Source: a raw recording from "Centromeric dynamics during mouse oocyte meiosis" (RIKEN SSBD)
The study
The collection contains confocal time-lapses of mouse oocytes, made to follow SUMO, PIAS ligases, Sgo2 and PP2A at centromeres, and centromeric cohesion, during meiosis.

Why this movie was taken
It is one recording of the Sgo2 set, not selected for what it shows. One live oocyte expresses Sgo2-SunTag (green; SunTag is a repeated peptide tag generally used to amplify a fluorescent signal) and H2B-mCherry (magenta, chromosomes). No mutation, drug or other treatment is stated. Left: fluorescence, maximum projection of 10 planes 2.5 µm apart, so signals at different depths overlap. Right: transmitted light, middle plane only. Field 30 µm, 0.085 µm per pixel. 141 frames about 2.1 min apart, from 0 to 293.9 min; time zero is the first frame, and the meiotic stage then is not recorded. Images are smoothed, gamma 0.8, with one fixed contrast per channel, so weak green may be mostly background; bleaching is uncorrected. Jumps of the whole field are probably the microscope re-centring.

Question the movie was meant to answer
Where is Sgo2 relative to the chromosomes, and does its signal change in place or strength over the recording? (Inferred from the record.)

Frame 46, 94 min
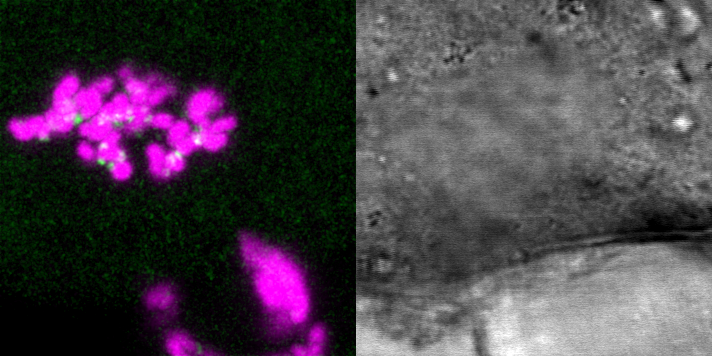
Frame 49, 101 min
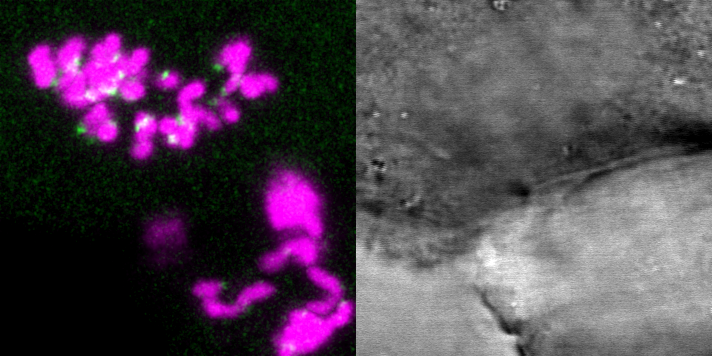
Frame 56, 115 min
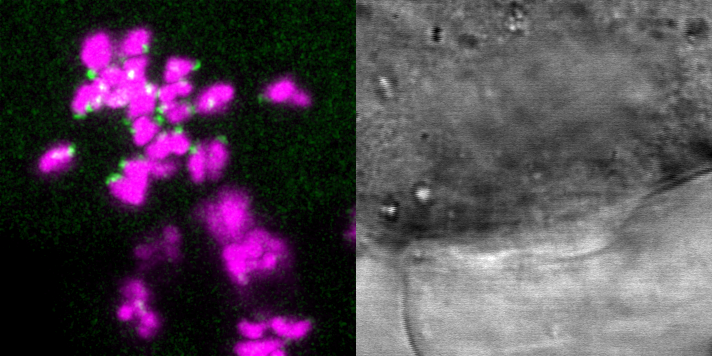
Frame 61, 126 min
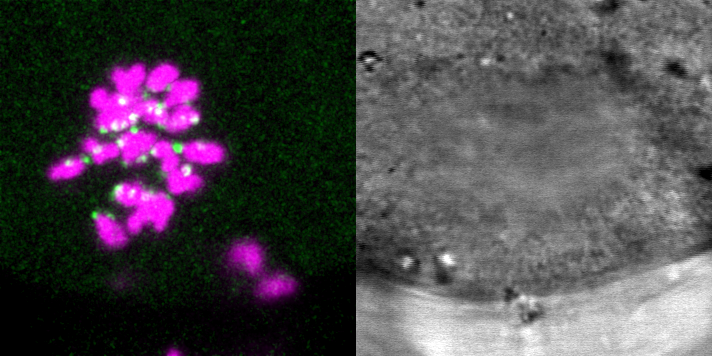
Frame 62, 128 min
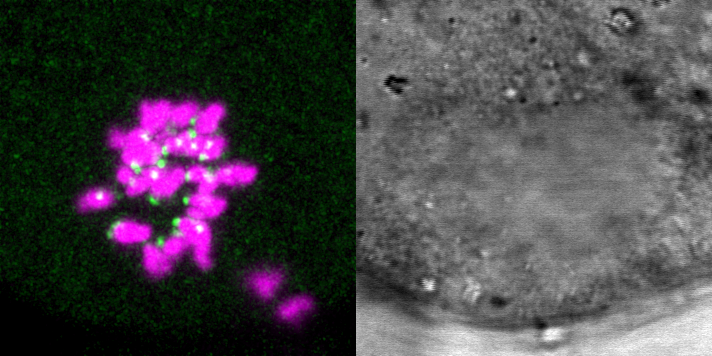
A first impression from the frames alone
Outliers leave the group arms-first with centromeres trailing, then return centromere-first. Seen: both outliers carry their Sgo2 focus mainly on the end facing the main group while they stand apart (109-118 min), and the inward end leads when they are drawn back (120-126 min). Note 7 credited their departure to microtubules capturing centromeres, but a kinetochore pulled outward should lead and put the focus on the outer end. Inference: outward dispersal may come from pushing on arms (chromokinesins, growing microtubules, an expanding spindle ball) or from mutual repulsion. Only the return looks kinetochore-driven. Early meiosis II could thus have a push-out phase before a pull-in phase. Projection and oocyte rolling could fake part of the separation.

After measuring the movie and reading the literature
One of two straying chromosomes leaves centromere-first
In one mouse egg cell entering its second meiotic division, one of two chromosomes that stray from the group starts out with its centromere end in front and turns round before returning, which speaks against the idea that both are pushed out arms-first; the other may leave arms-first, but its signal is too faint to be sure.

Two decisive tests cannot be run: which end leads in 3D, and what the microtubules do. The movie is a maximum projection without labelled tubulin, so tumbling in depth could produce part of what follows, above all an apparent flip of a chromosome.

After the first meiotic division this oocyte's chromosomes clump, individualise, spread and regather. The spread is real: radius of gyration rises from 5.0 to 6.3 µm (94-105 min) and falls to 4.9 by 126 min, with chromatin area roughly steady at 89-101 µm². Two chromosomes go furthest, on opposite sides, to about 11 and 12.5 µm from the rest. The first reader said both leave arms-first and inferred an early push on arms.

Their centromeres do face inward while they stand apart: clearly for the left one (frames 53-59), faintly for the right, whose Sgo2 is clearly above background in only two frames.

The departure claim fails for the left chromosome, which had mostly left before the reader began scoring. In its three outward steps Sgo2 is ahead by 0.57 and 1.13 µm, then near the middle (-0.23); none is clearly arms-first. At the start of inward steps Sgo2 is ahead in 4 of 5. One of those two leading outward steps uses a chromosome still touching its neighbour. By frame 60 the focus is central again, so its inward position is not constant.

The right chromosome made only one outward step of at least 0.5 µm after parting. That step is arms-first, but its focus is at noise level. It had stood at the group's edge with its inner end in an Sgo2-rich hub, and being left behind would look the same as being pushed.

Elsewhere, dispersal repeats in L10 and L13, but 0 of 2 measured outliers leave arms-first; both go mainly broadside, and neither shows the left chromosome's pattern either. A second L10 chromosome, by eye only, points an arm outward. L5 has no usable foci. Group-wide, centromeres sit inside the chromatin throughout expansion, so centromere-led exit is not a group rule.

The source paper was not found. The dispersal is published: 3D tracking in mouse oocytes showed rapid poleward movement at entry to prometaphase II, a few chromosomes reaching 15 µm at about 1 µm/min, attributed to likely syntelic attachment (PMC6680117). The left chromosome fits in distance and speed; pulling by its kinetochore is inferred. What is left as new, which end leads, rests here on one chromosome in one oocyte. A general arm-pushing phase is not supported; it is not excluded for the right chromosome.

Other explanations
1. A general push-out of arms by chromokinesins or growing microtubules (first reader): about 15%. For: right outlier's one outward step (focus at noise), one L10 chromosome by eye, slight inward bias of the L10 left outlier. Against: left outlier, 0 of 3 outward steps clearly arms-first; L13 outlier broadside. Untested: no motor depletion.
2. Mixed: left pulled by its kinetochore, right left behind arm-out as a shared centromere hub comes apart: about 30%. It overlaps the best explanation for the left. For: Sgo2-rich links between right-hand chromosomes at frames 48-50. Against: links may be overlap in projection.
3. Passive tumbling or oocyte rolling in projection accounts for the left focus order: about 25%; for most of the separation: about 10-15%. For: the focus crosses the chromosome face at 51-52 while the chromosome looks shorter (2.7-3.0 vs 3.0-3.5 µm later). Against: the left gap opens from 0.3 to 3.7 µm in two frames.
4. Left identity swapped between frames 50 and 51: about 7%; needs a 4 µm exchange with its neighbour in one interval. The smooth path fits without it.
These overlap and do not sum to one.

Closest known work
Nearest: PMC6680117 (opened), 3D tracking of CENP-C/H2B in mouse oocytes from anaphase I to metaphase II. Same: maximal clumping at interkinesis, rapid dispersal at prometaphase II, a few distant chromosomes to 15 µm at about 1 µm/min, then alignment; poleward movement attributed to likely syntelic attachment. Left as new: which end leads on the way out and back, which the passages I read do not score; here that is one chromosome in projection. Others: PMC11442388 (opened), Aurora B/C in meiosis II; no leading-end test in passages read. PMC5832872 (opened), HeLa prometaphase rosette, dynein-driven poleward kinetochore motion opposed by Kid; mitosis. PMC9101661 (opened), review: peripheral polar chromosomes first move poleward, then congress; human mitosis. PMC12457643 (opened), meiosis I belt, chromosomes congress along the spindle surface; no leading-end test in passages read. PMC5268449 and PMC6065292 (not opened): Kif4 in mouse oocytes.

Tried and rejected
Group-wide ratio of Sgo2 radius to H2B radius as a test of arms-out timing: main movie 0.73-0.88 throughout expansion and contraction, no switch; 0.62-0.85 in later frames 70-110. This is mildly against a centromere-outward departure as a group rule: centromeres lie on average inside the chromatin even while the group expands. Projection overlap makes it indecisive. In L10 it falls from 1.0-1.1 (frames 72-80) to 0.7-0.9 (84-90), but Sgo2 brightens meanwhile, so not used. Right-outlier values at frames 59-60 of checks rejected as a probable identity switch. Other movies' outliers could not be called by radial position because foci lie mainly sideways. Could not be run: rigid-rotation removal and 3D leading-end tracking (no z), microtubule attachment, motor depletion.

